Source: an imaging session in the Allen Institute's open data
# At the top of visual cortex, different pictures call up different cells

Judged by moving stripes alone, the uppermost neurons of this mouse's primary visual cortex look mostly idle. Three quarters of them gave no clear response. Yet when the screen changed to flashing spots, the stripe cells fell quiet and another set took over. Photographs brought in a third set, and a film a fourth. When each stimulus returned, up to 44 minutes later, its cells returned with it. By the end of the hour, four cells in five had responded to something, although only about 3% were strongly active at any moment.

Some cells were so particular that a small turn of the eye changed their response to a patch of stripes two- or threefold. The largest change in the animal's state, a sudden run after 55 minutes of sitting, added activity but left the order in which cells responded to the film much as it was.

## The circuit and the experiment

Primary visual cortex receives the eye's signals through the thalamus. Much of that input arrives in the middle layers and is passed up to the excitatory neurons of layers 2 and 3, which send it on to other cortical areas. Above them lies layer 1, a mesh of dendrites and axons with few cell bodies. Each neuron responds to a small region of the visual scene, its receptive field, and is restrained by local inhibitory cells.

This session, from the Allen Institute's V1 Deep Dive project, sampled the border where layer 1 gives way to layer 2. A two-photon microscope scanned six planes, 50 to 130 micrometres deep, six times a second. The mouse was a male of almost five months whose excitatory neurons made GCaMP6s, a protein that brightens when a cell fires. Counting cells seen in several planes only once leaves 665 neurons, 95% of them at 82 micrometres or deeper. Response sizes below are percentages of a cell's usual brightness, after removing the glow of the surrounding axons and dendrites, known as the neuropil. "Activity" means large brightenings, which probably reflect bursts of spikes.

The mouse had no task. With its head fixed above a running wheel, it saw drifting stripes (gratings) that filled the screen, in twelve directions but only two widths, and the same stripes confined to a patch. It also saw scattered light and dark spots, 118 flashed photographs (12 of them in an extra block), a two-minute film shown about eight times, and five minutes of plain grey. It was still for 99% of the first 55 minutes, then ran at about 25 centimetres a second for most of the last three.

## 1. The active population changes with the stimulus

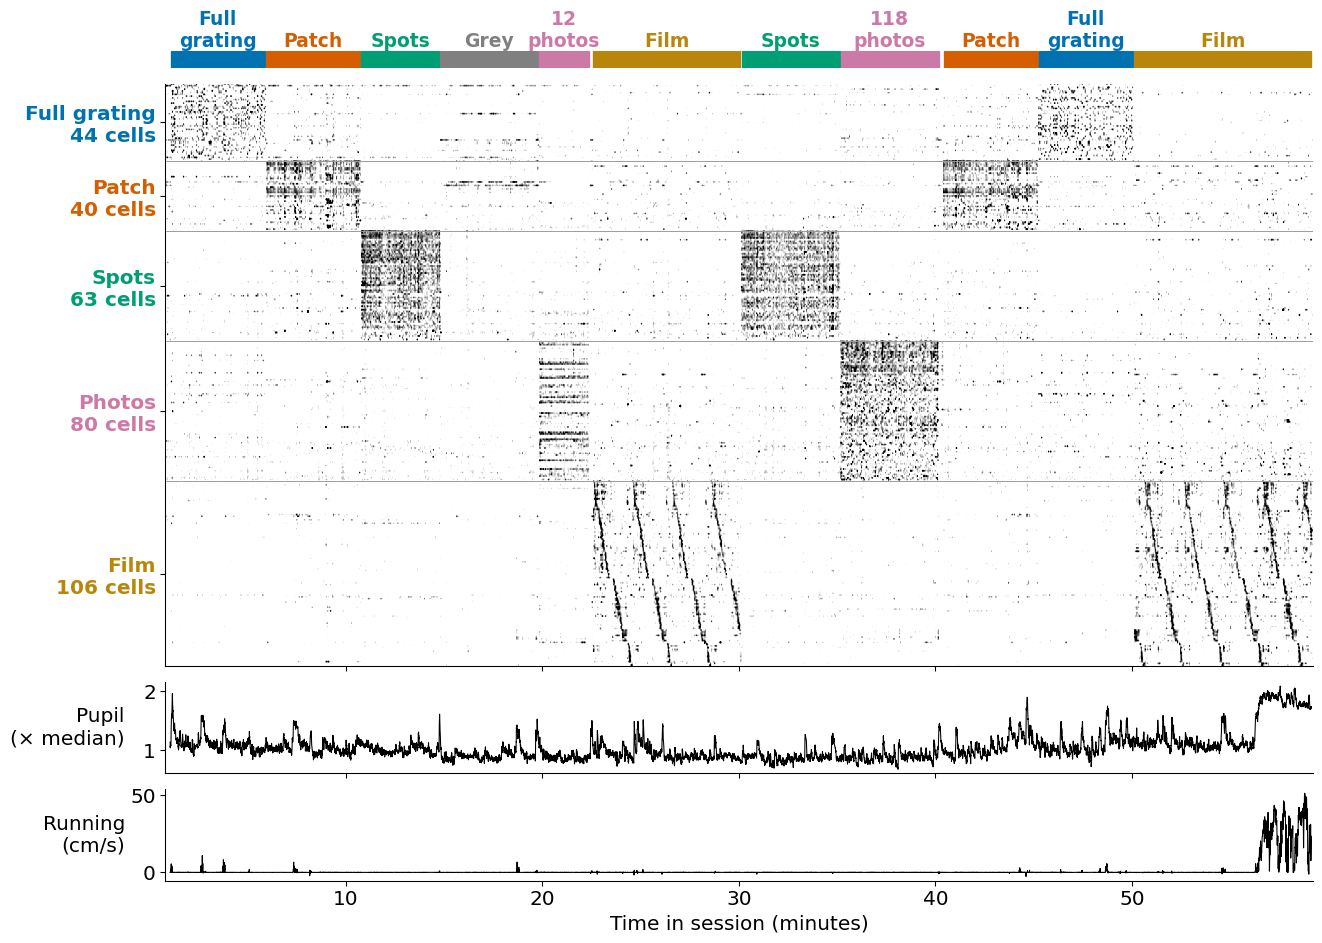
Each row above is one cell from the more active half of the population, and dark marks show its activity. Cells are grouped by the stimulus they preferred in its first block, so the second block is an independent test. For photographs, the two halves of the longer block serve this purpose.

Of these 333 cells, 95% kept the same favourite, where chance would give 23%. Across all cells the figure was 79%. Within any one stimulus, the busiest tenth of the population, 66 cells, produced 62 to 92% of all activity. Two blocks of the same stimulus shared on average 54 of those 66 cells. Blocks of different stimuli shared 7, which is what random draws would give. Being a leading cell for one stimulus thus said almost nothing about the next. The main exception was the two kinds of grating, which shared about 16.

Full-screen gratings reliably drove 14% of all cells, the patch 18%, spots 17%, photographs 13% and the film, which ran longest, 50%. These shares depend on the cut-off: counting faint signals too, up to half of the cells showed some preference among gratings. Of the 493 cells with no clear response to either grating, 357 responded to something else, most often the film. Of the 63 spot cells, 58 had a clear receptive field, yet only 6 responded to the striped patch shown in that part of the screen, no better than the population at large.

Slow drift cannot explain groups that vanish and return on cue. Nor can arousal, since 92% kept their favourite when the comparison was limited to still periods with similar pupil size. The groups were intermingled in the tissue and did not differ detectably in depth.

Two results argue against calling them five cell types. First, the film's opening and closing minutes shared only 14 or 15 of their leading 66 cells, so different scenes were nearly as distinct as different stimuli. Two non-overlapping sets of photographs shared many more, 44, perhaps because those cells favour flashed presentation, or because each set held such varied scenes. Second, the division is sharpest for strong firing. A typical cell in the figure produced 94% of its large events during its favourite stimulus, but only about half of its total signal when small fluctuations and noise were included.

Other work, in anaesthetized mice, has found that the share of cells driven by gratings is about half at a depth of 150 micrometres and around 90% in layer 4 (O'Herron and colleagues, 2020, eNeuro). Natural images are also known to be carried by a few strongly responding cells (Yoshida and Ohki, 2020, Nature Communications). This session suggests that many of the shallow cells that ignore gratings are waiting for a different stimulus. A probable mechanism is broad inhibition combined with a high firing threshold, so that only cells whose inputs match the picture closely break through.

## 2. Enlarging a grating changes which cells respond

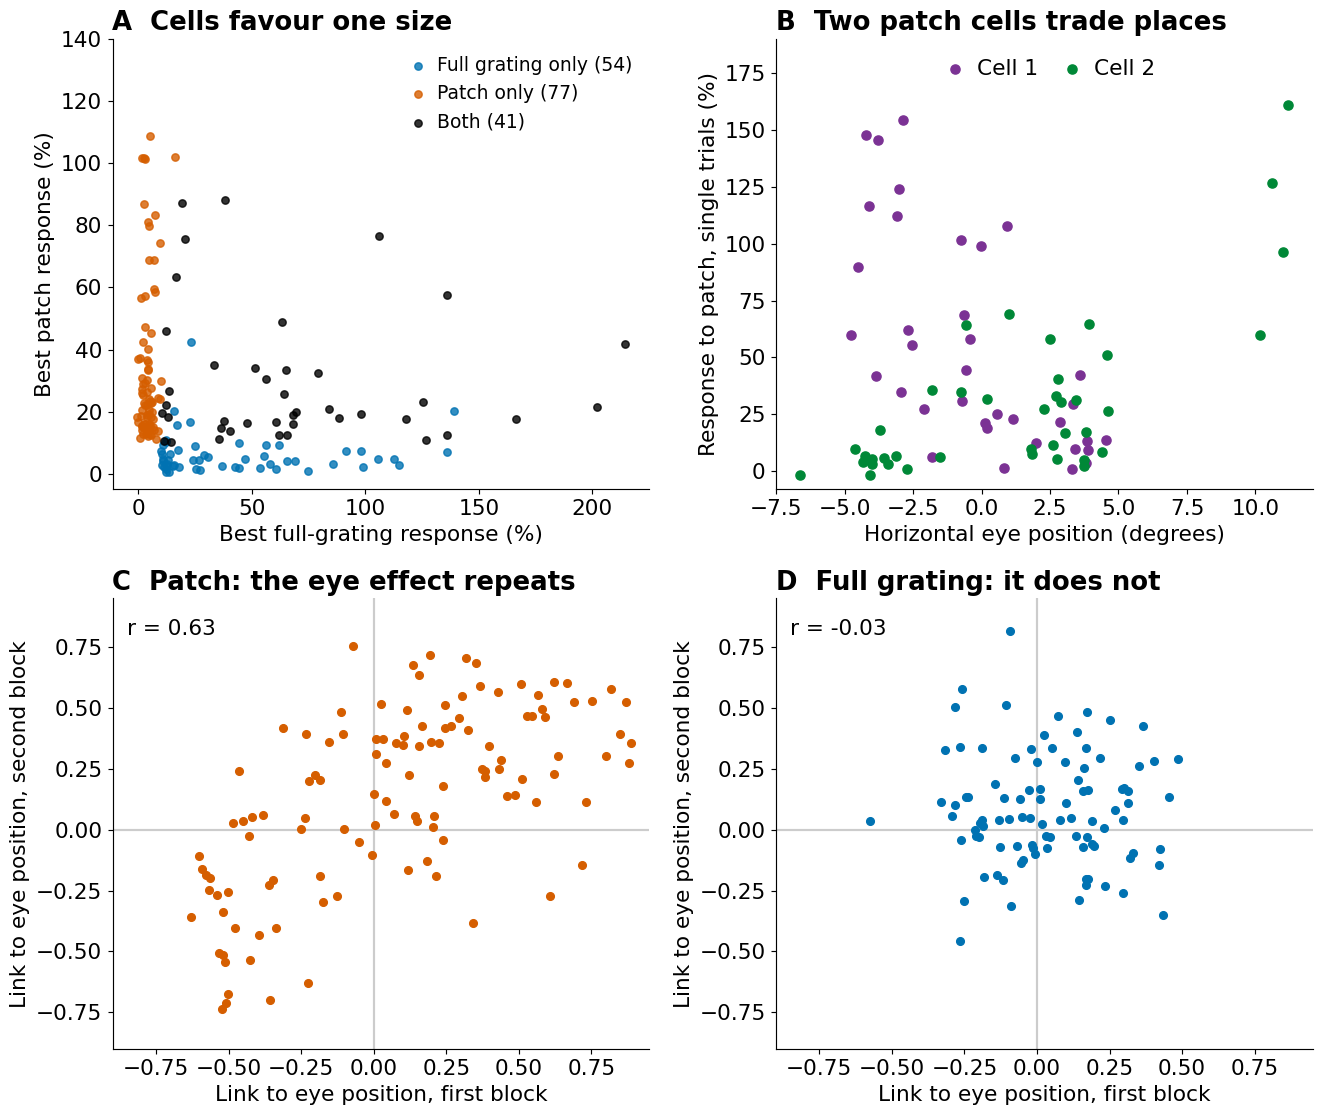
The patch and the full screen carried the same stripes at the same speeds. Even so, strongly responding cells mostly favoured one or the other (panel A). The patch drove 118 cells, the full screen 95, and both 41. When the best stripes for a patch cell were extended across the screen, its response typically fell to 15% of its former size.

This is surround suppression, and one mechanism for it is known. Inhibitory neurons containing somatostatin collect excitation from a wide area of layers 2 and 3, and so inhibit their neighbours more as a stimulus grows (Adesnik and colleagues, 2012, Nature). They were not recorded here, but they are a likely contributor.

The reverse effect was just as strong. Full-screen cells typically gave the patch only 10% of their full-screen response. Imperfect aim explains some of this, because the local receptive fields were centred, on average, roughly 6 degrees from the patch's centre. However, among the strong full-screen cells, the response rose only from 6% to 11% when the eye brought the patch into better alignment. It reached about a quarter during one unusually large glance. These cells may need long contours, supplied through horizontal or feedback connections. That is a guess, since only two sizes were shown.

The strong full-screen cells also signalled the tilt of the stripes while largely ignoring their direction of travel. Among the 55 cells with responses above 30%, reversing the motion typically left 89% of the response, whereas turning the stripes through a right angle left essentially none. Not one preferred a direction by three to one. Of 42 patch cells above the same level, 9 did.

## 3. A small turn of the eye shifts the balance among patch cells

A head-fixed mouse does not hold its gaze fixed. This one made 81 detected rapid eye movements while sitting, typically about 9 degrees each, and often held the new position for many seconds. The receptive fields moved across the screen with the eye. That shift provides the approximate scale in degrees used here.

During the patch, horizontal eye position ranged over about 10 degrees, apart from rare extremes. This mattered for 64 of the 118 patch cells, after allowing for pupil size, against about 7 expected by chance. Some responded more with the eye to one side and others with it to the opposite side (panel B shows one of each). Each cell tended to show the same dependence in two blocks 35 minutes apart, with a correlation across cells of 0.63 (panel C).

The effect was large. Forty cells that favoured one side in the first block responded two to three times as strongly on that side in the second, for a difference of only about 7 degrees. They did so even though the pupil was smaller then, which would normally have weakened them. About thirty cells favouring the other side changed roughly twofold in the opposite direction, though a wider pupil may have helped these.

The full-screen grating helps separate two explanations. A signal reporting the eye's position in the head should alter those responses too. A shift of the image on the retina should not, because full-screen stripes cover the receptive field wherever the eye points. Only 7 of 95 full-screen cells depended on eye position, about the chance number, and the dependence did not repeat (panel D). Among cells driven by both gratings, eye position mattered for a third with the patch, but only at chance level with the full screen.

Many patch cells therefore probably respond to exactly where the patch and its border fall on their excitatory centres and suppressive surrounds. Part of what looks like unreliable firing in these cells is a faithful response to a changed retinal image.

## 4. A few cells are busiest when there is nothing to see

On the grey screen, the population's activity fell to between a quarter and a half of its level during stimulation. What remained was highly concentrated. Fourteen cells, 2% of the total, stood out in the first half of the grey period and went on to produce 67% of all activity in the second half. Two of them supplied half of that share.

Rich pictures nearly silenced the group. Its combined activity fell to 11% of its grey-screen level during the film and to under 10% during the photographs. The patch and the spots, which leave most of the screen grey, spared about half. Six of the cells dimmed when a full-screen grating appeared and brightened again in the one-second gaps. This happened in both grating blocks and was visible before the neuropil was subtracted, so the subtraction did not create it.

Only three of the six were clearly more active on blank trials than on grating trials. The others may instead respond to the grating's disappearance. The group was not a pure class either. Only eight of the fourteen were busier on grey than during every stimulus, and a few were strongly driven by the patch or the spots. They are plausibly cells that sit above threshold at rest and so reveal the widespread inhibition that a picture recruits. The same inhibition would be invisible in their already silent neighbours.

## 5. With a small pupil, the surrounding tissue pulses

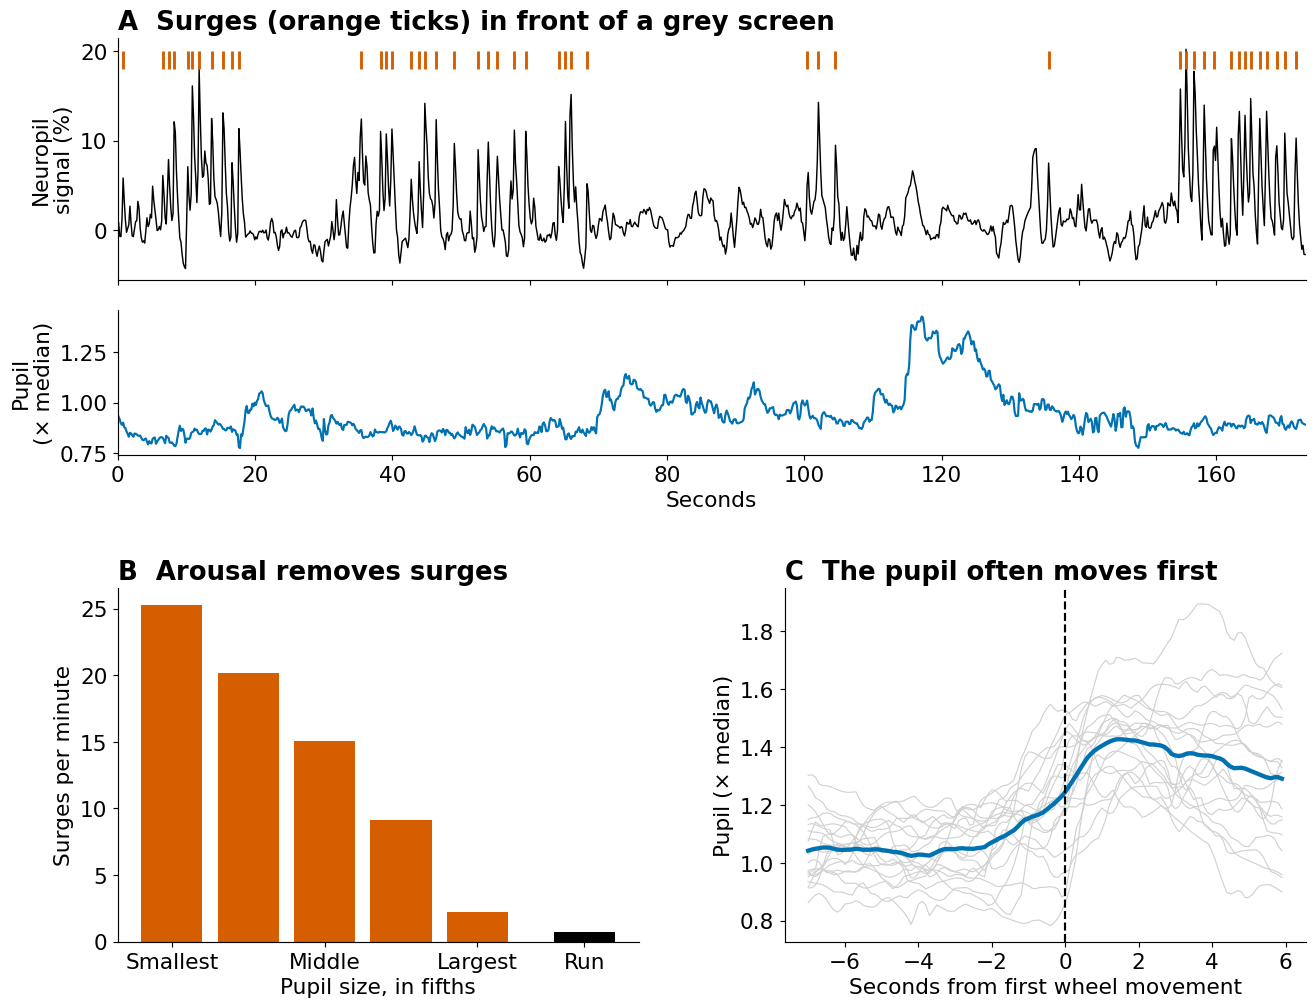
While most cell bodies were quiet, the neuropil around them was not. It produced trains of surges, each brightening by about 10% for roughly 0.4 seconds (panel A). There were 74 in the five minutes of grey, typically 1.2 seconds apart within a train. They appeared at all six depths, and opposite corners of the imaged area fluctuated together, with correlations of about 0.9.

Few cell bodies joined in strongly. A typical surge coincided with the start of a large event in 6 or 7 of the 665 cells, compared with 2 at other times. The surges thus probably reflect shared input, or weak firing spread over many cells, which removing the neuropil's glow would hide.

They depended steeply on pupil size, a standard sign of arousal. Across the sitting period, there were 25 a minute in the fifth of the time when the pupil was smallest and 2 a minute when it was largest. During the run there was less than one a minute (panel B). Some of these surges will have been triggered by stimuli, but the relation held within all eleven blocks, including the unchanging grey screen. Surges were commonest when the mouse was stillest, which argues against movement of the brain as their source.

Vision continued in this state, but more weakly. Cells with clear receptive fields responded to spots about a quarter less during trains of surges. Likewise, 105 of the 118 patch cells tended to respond more when the pupil was wider, after allowing for eye position.

Slow, synchronized cortical activity is known to grow as the pupil constricts, and dilation tracks the activity of noradrenaline and acetylcholine fibres in cortex (Reimer and colleagues, 2016, Nature Communications). A lull in these inputs probably let this circuit slip into a drowsy rhythm. Some related mouse lines show epilepsy-like events, which can also appear mainly in the neuropil but usually spare visual cortex (Steinmetz and colleagues, 2017, eNeuro). The graded sizes and close link to arousal favour ordinary drowsiness here, but no electrical recording is available to settle it.

## 6. The pupil sometimes widens before the wheel moves

The mouse moved the wheel after a rest on 19 occasions, mostly in brief shuffles. On average, its pupil began to widen about two seconds beforehand (panel C above). It was about a tenth wider in the last second before movement and about 35% wider just afterwards. The early widening was clear in slightly fewer than half of the starts. In the rest, the pupil opened only as the wheel turned. No surge occurred in the two seconds after any of these starts.

The neurons gave no detectable warning. Their summed activity did not rise significantly beforehand, and only one cell passed a test for advance activity, the number expected by chance. The pupil also widened by about a tenth before rapid eye movements. Population activity did rise modestly before those, but the wheel was sometimes already moving.

A reasonable guess is that shuffles and glances are both parts of a general awakening that begins elsewhere in the brain. The early widening could also accompany movements of the face or body that did not turn the wheel. With so few events, a weak preparatory signal in these cells could have been missed.

## 7. The film's sequence survives the change from sitting to running

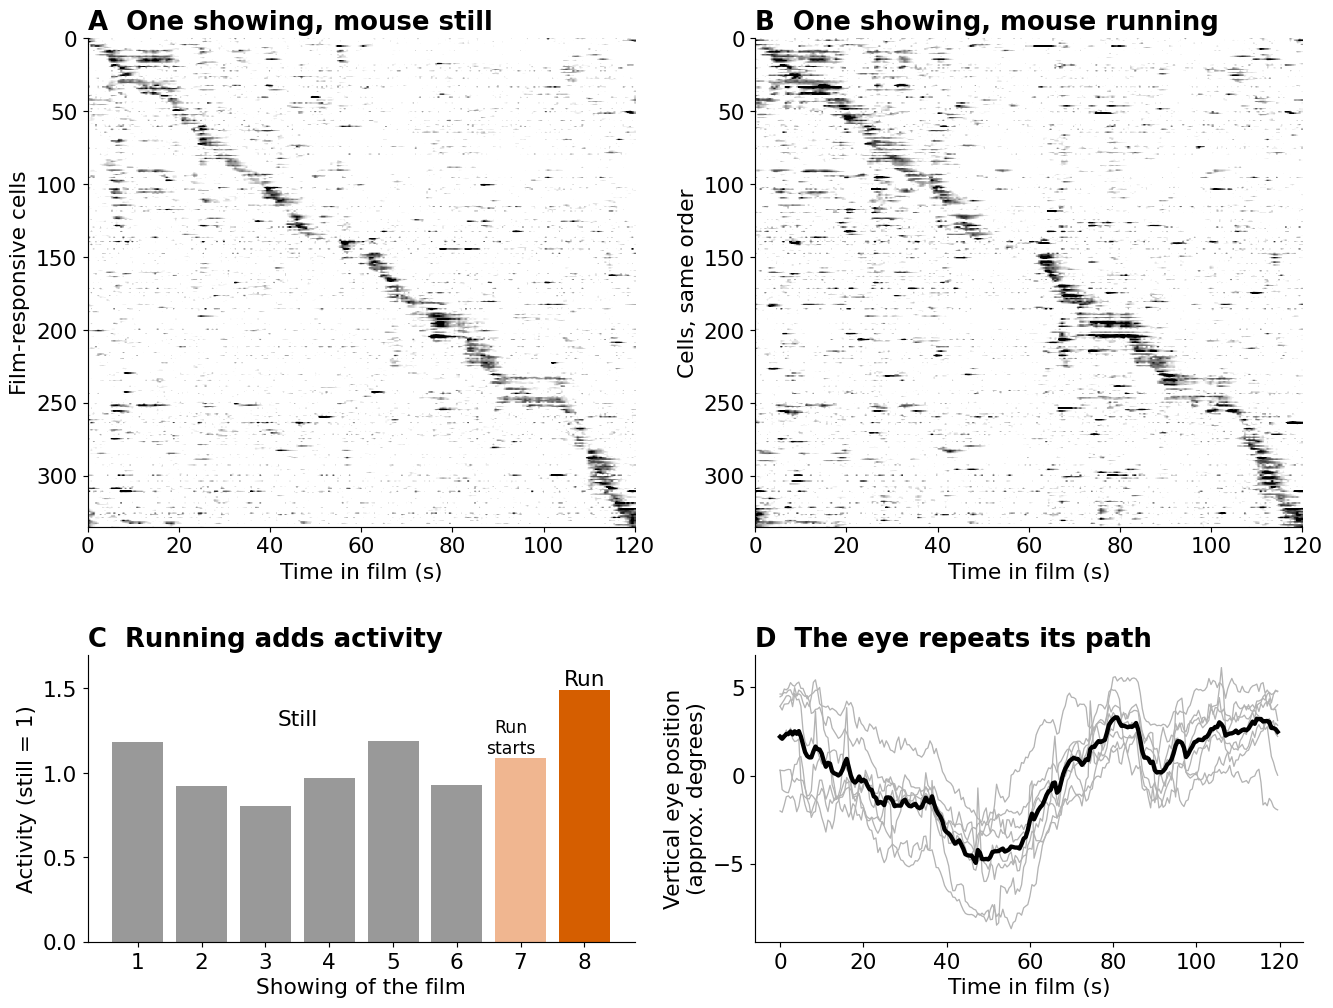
The film drove 335 cells, each typically above half its peak for only 4 of the 120 seconds. Together they formed a repeatable sequence. In panels A and B the cells are ordered using other showings, so the diagonal is a real repetition. From half a second of population activity in a still showing, the moment in the film could be identified to within one second 82 to 89% of the time. Chance is about 2%.

The mouse ran through most of the eighth showing, with its pupil about 1.9 times its usual diameter. Activity was 49% above the average of the six still showings, which themselves varied by about 20% either way (panel C). With small fluctuations included, the rise was about 30%. A quarter of the film cells more than doubled their activity, compared with 4 to 15% in a still showing. Yet the timing held. The typical cell matched its usual time course with a correlation of 0.62, against 0.57 to 0.64 at rest. The pattern learned from the sitting mouse still identified the moment 80% of the time.

The extra activity was not a uniform amplification. At each cell's favourite moments it rose by only about 15%, whereas during the rest of the film it rose by about two thirds. Four fifths of the increase fell outside the usual peaks. Arousal may have lifted weaker visual inputs over the firing threshold, although the protein's glow may also level off during the strongest responses. The size of the boost is uncertain. There was only one run, late in the session, and in its last half minute activity was back within the still range for those scenes.

The film also steered the eye. On every showing, vertical eye position traced a similar slow path spanning about 8 degrees (panel D). Showings correlated at 0.73 on average, whereas time-shifted copies never exceeded 0.43. This is probably the optokinetic reflex, which makes the eye follow large moving images. Full-screen gratings likewise drew the eye slightly along with them on 79% of trials. Differences in gaze mattered only modestly for the film. The similarity of the population's pattern between showings fell from 0.68 with matched gaze to 0.61 when gaze differed by more than 10 degrees.

## What this suggests about the circuit

In this one mouse, the top of layer 2 behaved as a large reserve of specialists. The image on the retina selected a few of them, and for a grating its size and placement mattered greatly. Arousal went with stronger, somewhat broader responses and with an end to the pulsing of the surrounding tissue, but had much less influence on which cells were chosen.

The fractions apply to neurons active enough to be detected, and isolated spikes were probably missed. Wholly silent cells would make the true population sparser still. Whether these specialists differ in their genes or their targets, or only in the particular inputs each happens to collect, is a question this recording cannot answer.

